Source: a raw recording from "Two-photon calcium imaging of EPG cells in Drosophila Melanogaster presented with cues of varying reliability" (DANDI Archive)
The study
Two-photon imaging of EPG (head-direction) neurons in head-fixed Drosophila walking on an air-supported ball, to ask how cue reliability shapes the heading signal and how cues are combined and learned. This is one of many recordings, not chosen for what it shows.
What is filmed: adult female, fly 23, 60D05/GCaMP7f; brighter means more calcium, a proxy for activity. The protocerebral bridge runs across the frame; each half maps the full circle of directions. Top: fluorescence, mean of 12 planes, so depth is lost. Bottom: rise above each pixel's 20th percentile, more smoothed; leftover brain movement also shows. Contrast is fixed; rigid motion correction; the view is rotated and perhaps mirrored; scale not recorded. 183 frames, 0 to 59.46 s, about 0.33 s apart (3 volumes averaged). A bright stripe is in closed loop: normal gain until 19.8 s (about frame 61), then inverted gain (stripe moves the wrong way when the fly turns). Heading on the ball, sampled every 1.5 s, is nearly constant at 7.5-12 s and 49.5-55.5 s, and changes by about 126 degrees between 57 and 58.5 s.

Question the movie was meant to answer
How does EPG activity across the bridge relate to the fly's turning before and after the stripe's gain is inverted?

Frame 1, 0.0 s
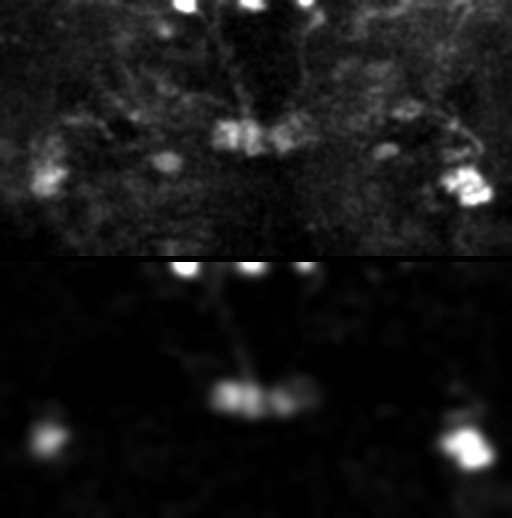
The EPG neurons form the fly's compass. Each one links a wedge of the ellipsoid body ring to one glomerulus of the protocerebral bridge, so the ring's single bump of activity appears once in each half of the bridge. In other work, local excitation and broad inhibition sustain the bump, self-motion signals rotate it as the fly turns, and visual inputs through plastic ring-neuron synapses anchor it to landmarks. Normally stripe and self-motion agree. Inverting the gain at 19.8 s will set them against each other, testing whether the bump follows the stripe, follows the turning, or relearns the mapping.

For now the cues agree, and GCaMP7f reports activity in the glomeruli flanking the midline and at both outer ends of the bridge, while the stretches between are quiet. This need not mean several headings: the innermost and outermost glomeruli of each half represent neighbouring directions, so the pattern fits one bump per half, wrapped across the ends of the map. The two dim spots between them almost vanish in the baseline-subtracted view, so they carry little extra activity. The bright bodies cut off beyond the bridge, with thin fibres running toward it, are probably EPG somata. One frame cannot show turning.

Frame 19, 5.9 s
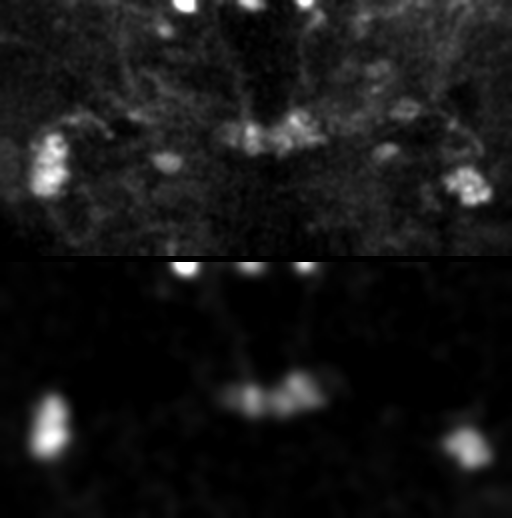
The EPG bump leans one way, swings back past its start, then reverses again, while the fly turns to and fro. By 2.3-2.6 s activity has shifted about 30 degrees toward the outer end of one half of the bridge (the first half) and the midline flank of the other (the second). By 3.9 s it has gone about 65 degrees the other way: in the first half activity has spread outward from the midline while the outer end nearly goes quiet; in the second, activity at the outer end extends inward. Both copies then reverse by about 70 degrees, and by 5.9 s the first half's outer end and the second half's midline flank are strongest.

Heading on the ball stays within 8 degrees until 3.0 s, falls about 50 by 4.5 s and rises about 75 by 6.0 s. The turns are therefore real, but 1.5 s samples are too coarse to pair with each swing, and the bump hasn't yet followed the last rise.

Both copies move the same way across the bridge, and activity lost at one end of a half-map is matched by gain at its other end. That supports one wrapped bump per half. With stripe and self-motion still agreeing, either could be driving it.

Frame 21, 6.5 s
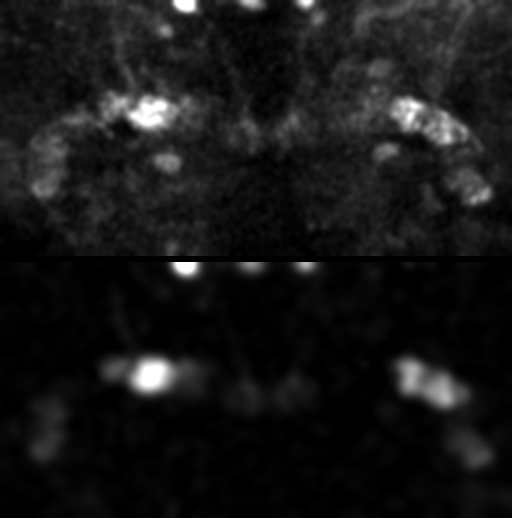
The heading bump rotates quickly to the middle of each half-map, so the wrapped pattern becomes what the first note predicted: one patch of active EPG neurons per half. At 6.2 s new activity extends outward from the midline in the first half and inward from the outer end in the second. By 6.5 s these mid-bridge glomeruli dominate, while the midline and outer ends fade. Both copies again move the same way across the bridge, reversing the last swing and going further, by more than three glomeruli, or about 155 degrees in 0.7 s.

A turn accompanies it: heading rises by 54 degrees between the samples at 6.0 and 7.5 s, and by 129 degrees since 4.5 s. The bump had not followed the earlier part of that rise, so the jump may be a late catch-up. In other work, PEN neurons drive such shifts by exciting EPG neurons ahead of the bump (PMC5440168), while inhibition silences those behind. The overlap at 6.2 s doesn't show two competing bumps: averaging volumes and slow GCaMP7f decay would smear one moving bump, and could also hide a jump. Stripe and self-motion still agree, so their contributions remain inseparable.

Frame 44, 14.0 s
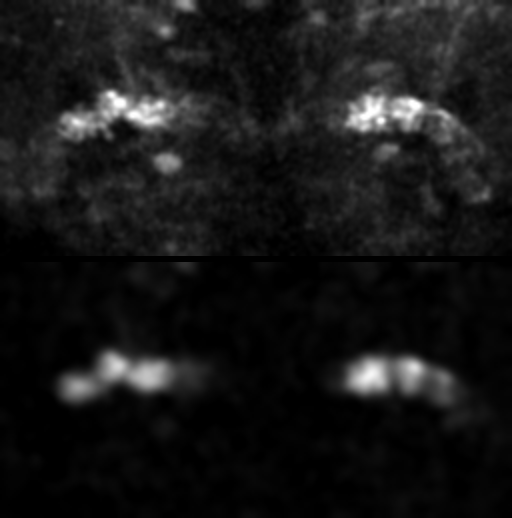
The EPG network holds its heading, then leans one way and shifts the other. From 7.8 to 10.5 s the active glomeruli stay put in both halves while the faint activity left at the midline and outer ends disappears, leaving one compact bump per half. Heading on the ball is constant from 7.5 to 12 s, so a steady bump is what a compass should show. Recurrent excitation probably sustains it, but the stationary stripe could hold it too.

Flanking glomeruli brighten weakly at 11.4 s and subside by 12.7 s. At 13.4-13.7 s the bump leans about 20 degrees, inward in the first half of the bridge and outward in the second, recruiting the next glomerulus there. By 14.0 s it has reversed: activity extends outward in the first half and inward in the second, the same direction as the jump before 6.5 s. The bump's centre shifts by about one glomerulus, roughly 40 degrees, and it broadens to three or four. The fly is turning only slowly, about 14 degrees from 12 to 13.5 s and 18 more by 15 s, so the bump moves back and forth more than the sampled heading does; small turns between samples could explain that. The probable somata dim more slowly than the glomeruli, perhaps because somatic calcium clears slowly, though brain movement could contribute.

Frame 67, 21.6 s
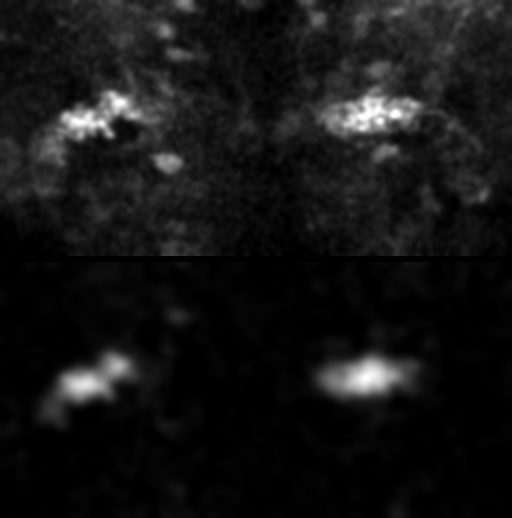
The EPG bump drifts back and forth by up to about one glomerulus, then makes a clearer shift around the time the gain inverts. After a brief return at 15.0 s, activity by 15.7 s leans outward in the first half of the bridge and inward in the second, staying near there to 16.7 s. By 18.3 s it has leaned back. From then to 21.6 s it reverses again and goes further: the trailing glomerulus dims, then falls silent in one half, while activity recruits the next glomerulus outward there and spreads toward the midline in the other. This is about 60 degrees, much slower than the jump before 6.5 s, and about two thirds of it is done by the time of inversion.

The match to turning is loose even before the cues conflict. Heading rises only 8 degrees from 15 to 16.5 s and falls 63 degrees from 18 to 19.5 s, yet the bump moves outward in the first half during both, and much less than the fly turns in the second. After inversion heading falls another 18 degrees by 21 s and the bump continues the same way, too small a step to show whether self-motion or the reversed stripe leads. Both copies still move together, and neither splits nor collapses in the first 1.8 s of conflict. Relearning the mapping would probably need longer.

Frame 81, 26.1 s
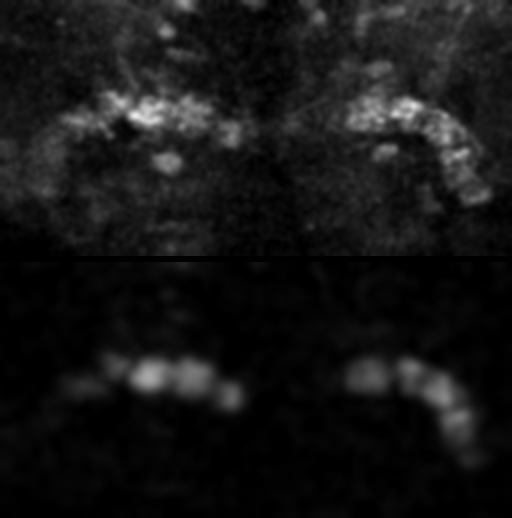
The EPG bump reverses its last shift, settles, then sets off again in the same new direction. At 22.2 s activity begins recruiting the next glomerulus toward the midline in the first half and outward in the second. By 23.2 s the old peak is mostly silent, a move of about 50 degrees since 21.6 s. Heading meanwhile rises by 84 degrees from 21 to 24 s. In five other flies of this study at normal gain, a rising heading moved the bump the opposite way across the bridge in 42 of 48 clear steps. If this fly's view has the same orientation, the reversed stripe is probably leading here rather than self-motion.

The bump then largely holds until 25.5 s, so the network can still sustain a localized bump under inverted gain. One copy is bright and compact, the other spread over two or three glomeruli, as expected because the half-maps are offset by half a glomerulus, 22.5 degrees (PMC9477501); here the copies differ by about 24 degrees.

At 26.1 s both copies suddenly stretch over about four glomeruli, further along the same path, as heading rises another 37 degrees between 25.5 and 27 s. The bridge's summed activity rises rather than falls, because the newly recruited glomeruli are simply dimmer at baseline. This is therefore probably a fast-moving bump smeared by averaging and slow GCaMP7f decay rather than one weakened by conflict.

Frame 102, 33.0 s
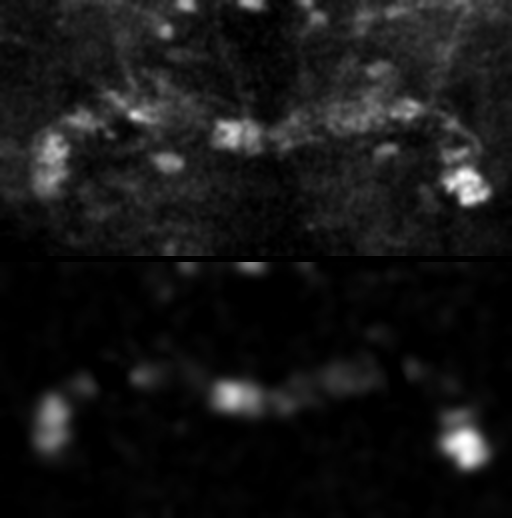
The EPG bump finishes its sweep, snaps back, holds, then briefly loses its single peak. From 26.1 to 28.4 s it slides about 60 degrees toward the midline in the first half and to the outer end in the second, becoming brighter and more compact, which favours the smear reading over a bump weakened by conflict. By 29.4 s it is back in the middle of each half, some 70 degrees, where it stays until 32.0 s. Heading rises from 145 to 182 degrees over 25.5-27 s and falls to 132 by 31.5 s, so the bump again moves the way the reversed stripe would carry it.

At 32.7 s activity is spread over most glomeruli of both halves with no clear centre. By 33.0 s it is concentrated in the first half's midline flank and the second half's outer end, with a weaker patch in the first half's outer glomeruli. Heading rises by 64 degrees between 31.5 and 33.0 s. A step of roughly 110 degrees by the short route would fit that turn and the direction seen since inversion, but the outer glomeruli lit at 32.7 s lie on the long route, so the path is undecided. Fast motion within averaged volumes could produce the spread; a brief failure of the single bump under conflict could too. One probable soma lights up at 28.4 s and fades after its likely glomerulus, supporting slow somatic calcium clearance.

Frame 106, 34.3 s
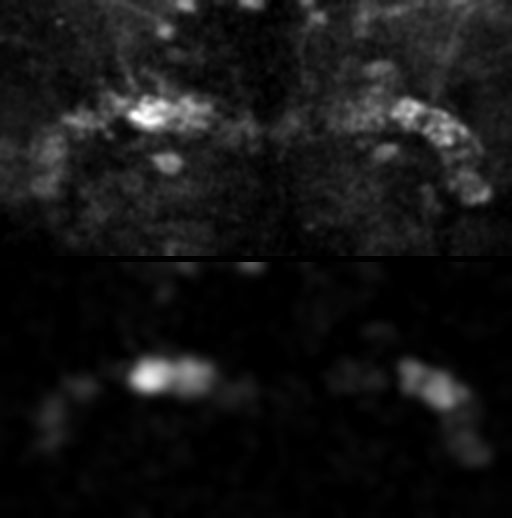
The EPG bump swings back and then stops within about 0.7 s. At 33.3 s activity spreads outward from the midline in the first half of the bridge and inward from the outer end in the second, dimming as it stretches over several glomeruli. By 33.7 s each half has one brighter patch about two glomeruli wide near its middle, while the old sites fade. This is about 100 degrees, and the sharpening after stopping again fits motion smear. The bump then holds until 34.3 s, probably through recurrent excitation, with weak activity still lingering in the first half's outer glomeruli.

The bump ends within about 30 degrees of where it was at 32.0 s. Heading rose 64 degrees by 33.0 s and then fell 67 by 34.5 s, so an excursion out and back is the simplest reading, in the direction the reversed stripe would give. A full circle of the bump has no matching full turn in the heading samples; it can't be excluded outright, because the first leg was undersampled and heading is reported only every 1.5 s.

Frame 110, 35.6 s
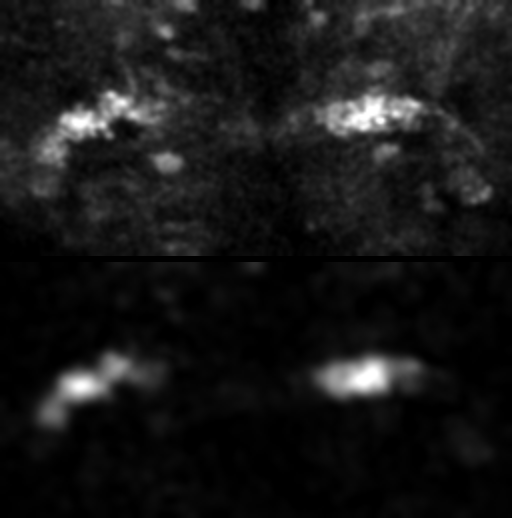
The EPG bump sets off again after a brief pause, in the same direction as the sweep that ended at 33.7 s but more slowly. Activity passes from glomerulus to glomerulus, outward in the first half of the bridge and toward the midline in the second. At 34.6 s the leading flanks begin to brighten while one trailing flank fades; by 35.0 s the old and new sites share the activity, and by 35.3 s the new ones dominate. Little shifts after that, so the bump is slowing. It has moved about 100 degrees in 1.3 s.

This orderly handover fits a rotating bump better than a jump, as expected if PEN neurons excite EPG cells ahead while inhibition silences those behind. Both copies stay strong as they move, and the dimmer one brightens, so conflicting cues aren't visibly weakening the compass. The fly turns at the same time: heading falls by 78 degrees from 34.5 to 36 s. The size is close, but the direction is the one a falling heading rarely gave at normal gain in other flies, so the reversed stripe is probably pulling the bump.

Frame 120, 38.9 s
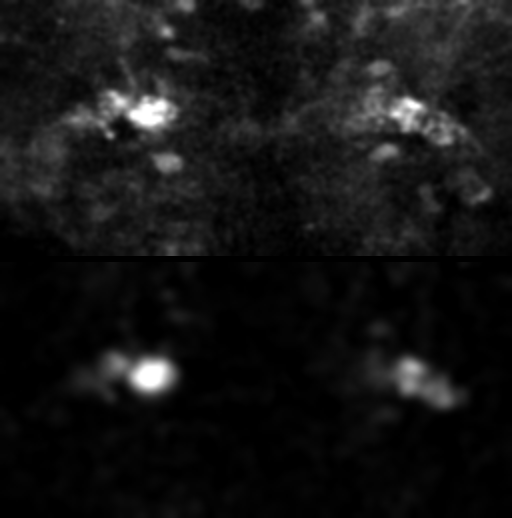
The EPG bump holds for about 1.5 s, then turns back the way it came. From 35.6 to 37.2 s the same glomeruli stay active in both halves, while the faint trailing activity left from the last sweep disappears, so that movement had indeed ended. At 37.9 s activity begins to recruit the next glomerulus toward the midline in the first half and extends outward in the second; by 38.2 s old and new sites share it, and by 38.9 s the new ones dominate. This is about 60 degrees in just over a second, again an orderly handover.

The fly reverses its turn too: heading rises 40 degrees from 36 to 37.5 s and 51 more by 39 s. The bump ignores most of the first part and matches the second, once more in the direction of the reversed stripe.

One copy now sits mainly in a single bright glomerulus, while the other is split between two. That fits the half-glomerulus offset between the half-maps: a bump centred on one glomerulus in one half falls between two in the other.

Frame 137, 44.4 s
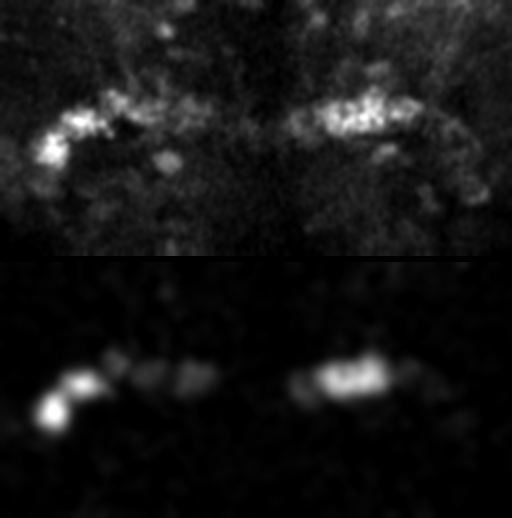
The EPG bump holds for nearly three seconds, then reverses and accelerates. Through 41.8 s the same glomeruli lead in both halves of the bridge, with only a slight lean ahead. By 42.5 s the old peak has dimmed and its neighbour shares the activity: outward in the first half, toward the midline in the second. The handover has barely advanced by 43.5 s. Within the next second activity reaches the outer glomeruli of the first half, a total shift of about 80 degrees since 41.8 s. A faint inner-middle glomerulus of the first half lights up at 44.4 s without a counterpart in the second, so it is probably not part of the bump.

The pairing with turning changes here. Heading barely changes from 39 to 40.5 s, falls 29 degrees by 42 s, then rises 63 by 45 s. Most of the bump's movement accompanies that rise, and its direction is now the one seen at normal gain in other flies. Self-motion, rather than the reversed stripe, probably led this shift, or the link between stripe and bump had begun to change.

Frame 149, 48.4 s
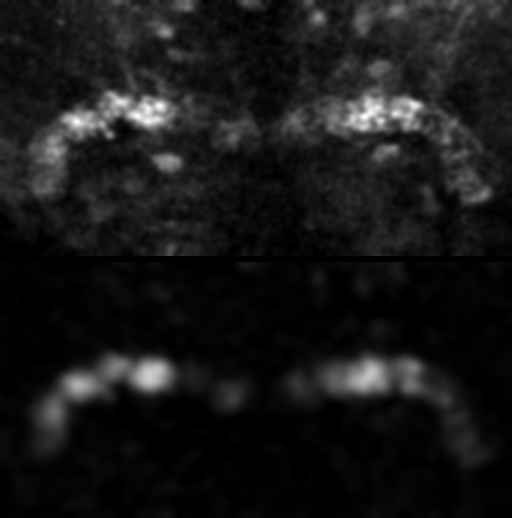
The EPG bump stops, holds, flickers into a second position, then moves and spreads. From 44.4 to 45.7 s it stays in the same glomeruli while heading is constant at 179 degrees at 45 and 46.5 s. At 46.7 s a second patch appears in each half, one beside the midline in the first and one at the outer end in the second, about three glomeruli from the main patch, which stays lit. It is already fading by 47.0 s. Both halves show it at matching places, so it is neural activity rather than brain movement.

By 47.7 s the first copy peaks mid-bridge and the second has shifted outward, about 85 degrees from 46.4 s. Heading falls only 29 degrees from 46.5 to 48 s, so the short way back is simpler than a trip around the ring, and it is the direction self-motion would give. The second patch could be a fast excursion caught within averaged volumes, or a brief competing bump favoured by the conflicting stripe.

At 48.4 s both copies have lower peaks and spread over four or more glomeruli. Rapid movement could smear them, or cue conflict could weaken the bump's confinement.

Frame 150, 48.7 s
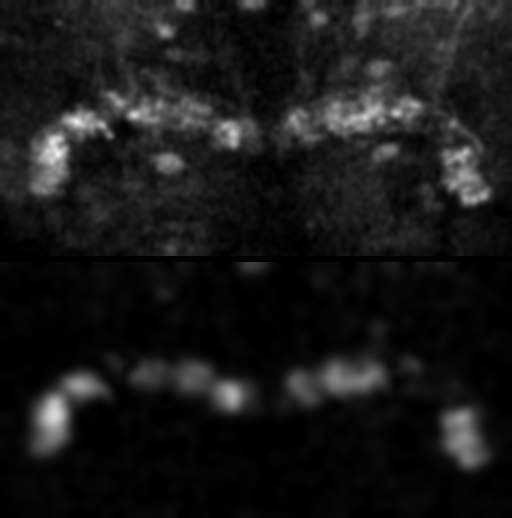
The EPG network again splits its activity between two patches in each half within a single frame interval. In the first half of the bridge, the mid-bridge peak collapses while the outer glomeruli and one beside the midline brighten together, three glomeruli apart. In the second half, activity retreats from the outer-middle stretch toward the midline, and the outer end switches on. These are nearly the same two places as at 46.7 s.

One frame can't show the bump travelling from one patch to the other. It may have jumped or made a very fast excursion within the averaged volumes, with calcium lingering at the old site, or two bumps may briefly have coexisted under conflicting cues. Heading falls by 42 degrees from 48 to 49.5 s, far short of a full turn, so steady circling isn't supported. Summed activity rises although the bump has lost its single peak, while the glomeruli just inside the outer patch of the first half stay nearly silent, so localized inhibition seems to survive.

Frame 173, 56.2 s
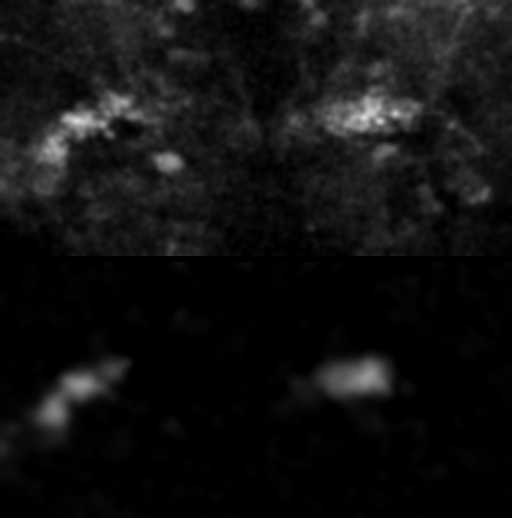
The EPG network recovers a single bump, then holds one heading while its activity slowly settles. The extra patches beside the midline and at the outer end fade from 49.0 s, and by 50.0 s they are nearly silent, leaving one patch per half of the bridge about 20 degrees from where it was at 48.0 s. The two-patch state was therefore a transient: the bump didn't end up carried around the map.

Heading is nearly constant from 49.5 to 55.5 s, so this sharpening fits motion smear. It doesn't exclude conflict, since inverted gain gives opposing motion signals only while the fly turns.

Yet until about 52.6 s activity still shifts outward in the first half and toward the midline in the second, by about one glomerulus, 30-45 degrees, while sampled heading changes by only 2 degrees. A turn is thus an unlikely cause; the bump relaxing toward the stripe's learned position, or lingering calcium, could explain it. Thereafter the bump stays put through 56.2 s. Both copies dim by roughly a quarter to a third from 51.3 s; in other work, EPG bump amplitude varies with turning speed (PMC5440168).

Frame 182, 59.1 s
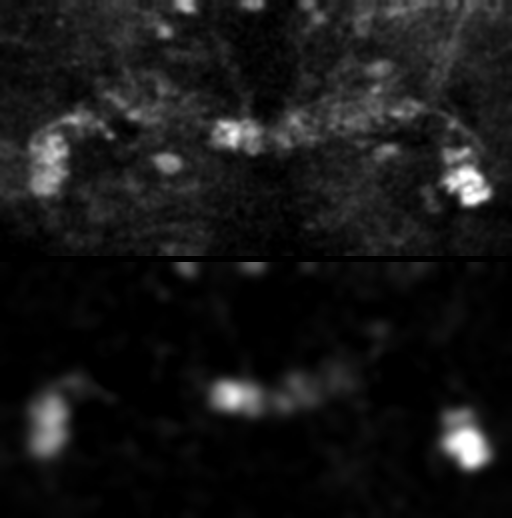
The EPG network leaves its hold, swings one way, then reverses into a sweep that wraps around the map. By 57.2 s the peak has moved inward in the first half of the bridge while activity extends outward in the second, about 70 degrees. It stays there at 57.5 s. By 58.2 s the first copy has run back toward its outer end and the second toward the midline. By 59.1 s the opposite midline flank and outer end dominate, as expected for one circular bump, a sweep of about 185 degrees from 57.5 s.

Heading rises throughout, by 38 degrees from 55.5 to 57 s and 126 more by 58.5 s, when the bump had moved about 120 degrees. So the bump reversed although the sampled turn did not. The first swing goes the way the reversed stripe would carry it; the second, during the fast turn, goes the way heading moves the bump at normal gain in other flies. Self-motion probably dominated the fast turn, though heading between samples isn't known. Summed activity more than triples from the hold to the sweep, in keeping with stronger drive during turning, although a smeared moving bump would also add to it.

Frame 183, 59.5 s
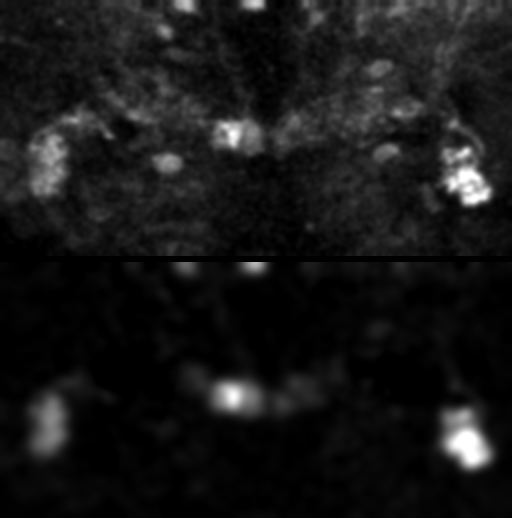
The EPG bump has nearly stopped after its wrap and is settling at its new heading. The same glomeruli lead as at 59.1 s: the midline flank in the first half of the bridge and the outer end in the second. The trailing activity weakens, most clearly beside the midline in the second half, while faint activity appears just ahead, outward from the first half's midline flank. Residual calcium clearing behind a slowing bump probably explains most of this, with at most a small further advance of about 15 degrees. One probable soma near the midline brightens after the glomeruli did, in keeping with slower somatic calcium.

Across the recording, the bump was mostly steady when heading was steady and moved when the fly turned. The direction of that link changed. From about 21 to 42 s it ran the way the reversed stripe moves; afterwards it was mixed, and the largest turn moved the bump the way self-motion would. The single bump broke down briefly at 32.7 s and 48.7 s but re-formed within about a second each time, so conflict did not lastingly destroy the compass. Whether the stripe's mapping was being relearned can't be told from these 40 s.

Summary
EPG neurons hold heading as one activity bump on a ring, copied into each half of the protocerebral bridge with an offset of about half a glomerulus. Recurrent excitation and broad inhibition probably sustain it, while self-motion and visual inputs move it. GCaMP7f showed the bump wrapped across the map's ends at 0 s, swinging back and forth, then jumping about 155 degrees to the middle of each half by 6.5 s. It held from 7.8 to 10.5 s, and later drifted by about one glomerulus.

After the gain inverted at 19.8 s, the bump alternated holds with handovers between neighbouring glomeruli. At 32.7 s activity briefly spread over most of the bridge; the bump swung back by 33.7 s, moved on about 100 degrees by 35.6 s, and reversed near 38 s. At 46.7 and 48.7 s each half briefly held two patches, then one bump re-formed by 50.0 s. It stayed put from about 52.6 to 56.2 s, then swept to the map's ends by 59.1 s. Both copies moved together throughout.

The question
The bump was steady while heading was constant (7.8-10.5 s; 52.6-56.2 s), apart from a shift of about one glomerulus at 50.0-52.6 s. When the fly turned, the direction of the link depended on time. In five other flies at normal gain, rising heading moved the bump outward in the first half of the bridge and toward the midline in the second in 42 of 48 clear steps. Before inversion this fly did so in its one large step (6.0-7.5 s), but otherwise tracked turning only loosely. From about 21 to 42 s the bump moved the opposite way, as if following the reversed stripe: 7 of 8 clear steps, correlation of bump and heading changes 0.74 over 20-43 s, leaving out the ambiguous event at 33 s. After 43 s the link was mixed. At 57-58.5 s a 126-degree turn moved the bump about 120 degrees in the normal-gain direction. So the reversed stripe probably led at first, and self-motion led some later turns. This assumes the same view orientation in all flies; stripe position isn't reported, and 40 s can't show relearning.

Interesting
1. The bump moved with the reversed stripe at 21-42 s but with self-motion in some later turns. Other flies under inverted gain mostly moved the self-motion way (39 of 51 clear steps), and one (fly 24) switched similarly. Cue control may switch within tens of seconds. Moderate confidence. Test with stripe position and full-rate heading, and by darkening the stripe mid-turn.

2. Activity spread or split into two patches at 32.7, 46.7 and 48.7 s. Fast motion within averaged frames, or competition between cues, could explain it; a milder spread occurred at 6.2 s without conflict. Low confidence in the cause. Inspect single volumes.

3. EPG activity rose with turning: at matched mid-bridge bump positions summed activity correlated with heading change (0.76 and 0.87 in two position ranges, 14 and 10 steps). Smearing of a moving bump could contribute. Moderate confidence; silence PEN neurons to test the cause.

4. Three probable somata were bright at 0 s and lagged particular end glomeruli; at 59.5 s two were brightening and the third stayed dim. They probably belong to different end-glomerulus EPG neurons. Moderate confidence. Label single cells to trace each soma.

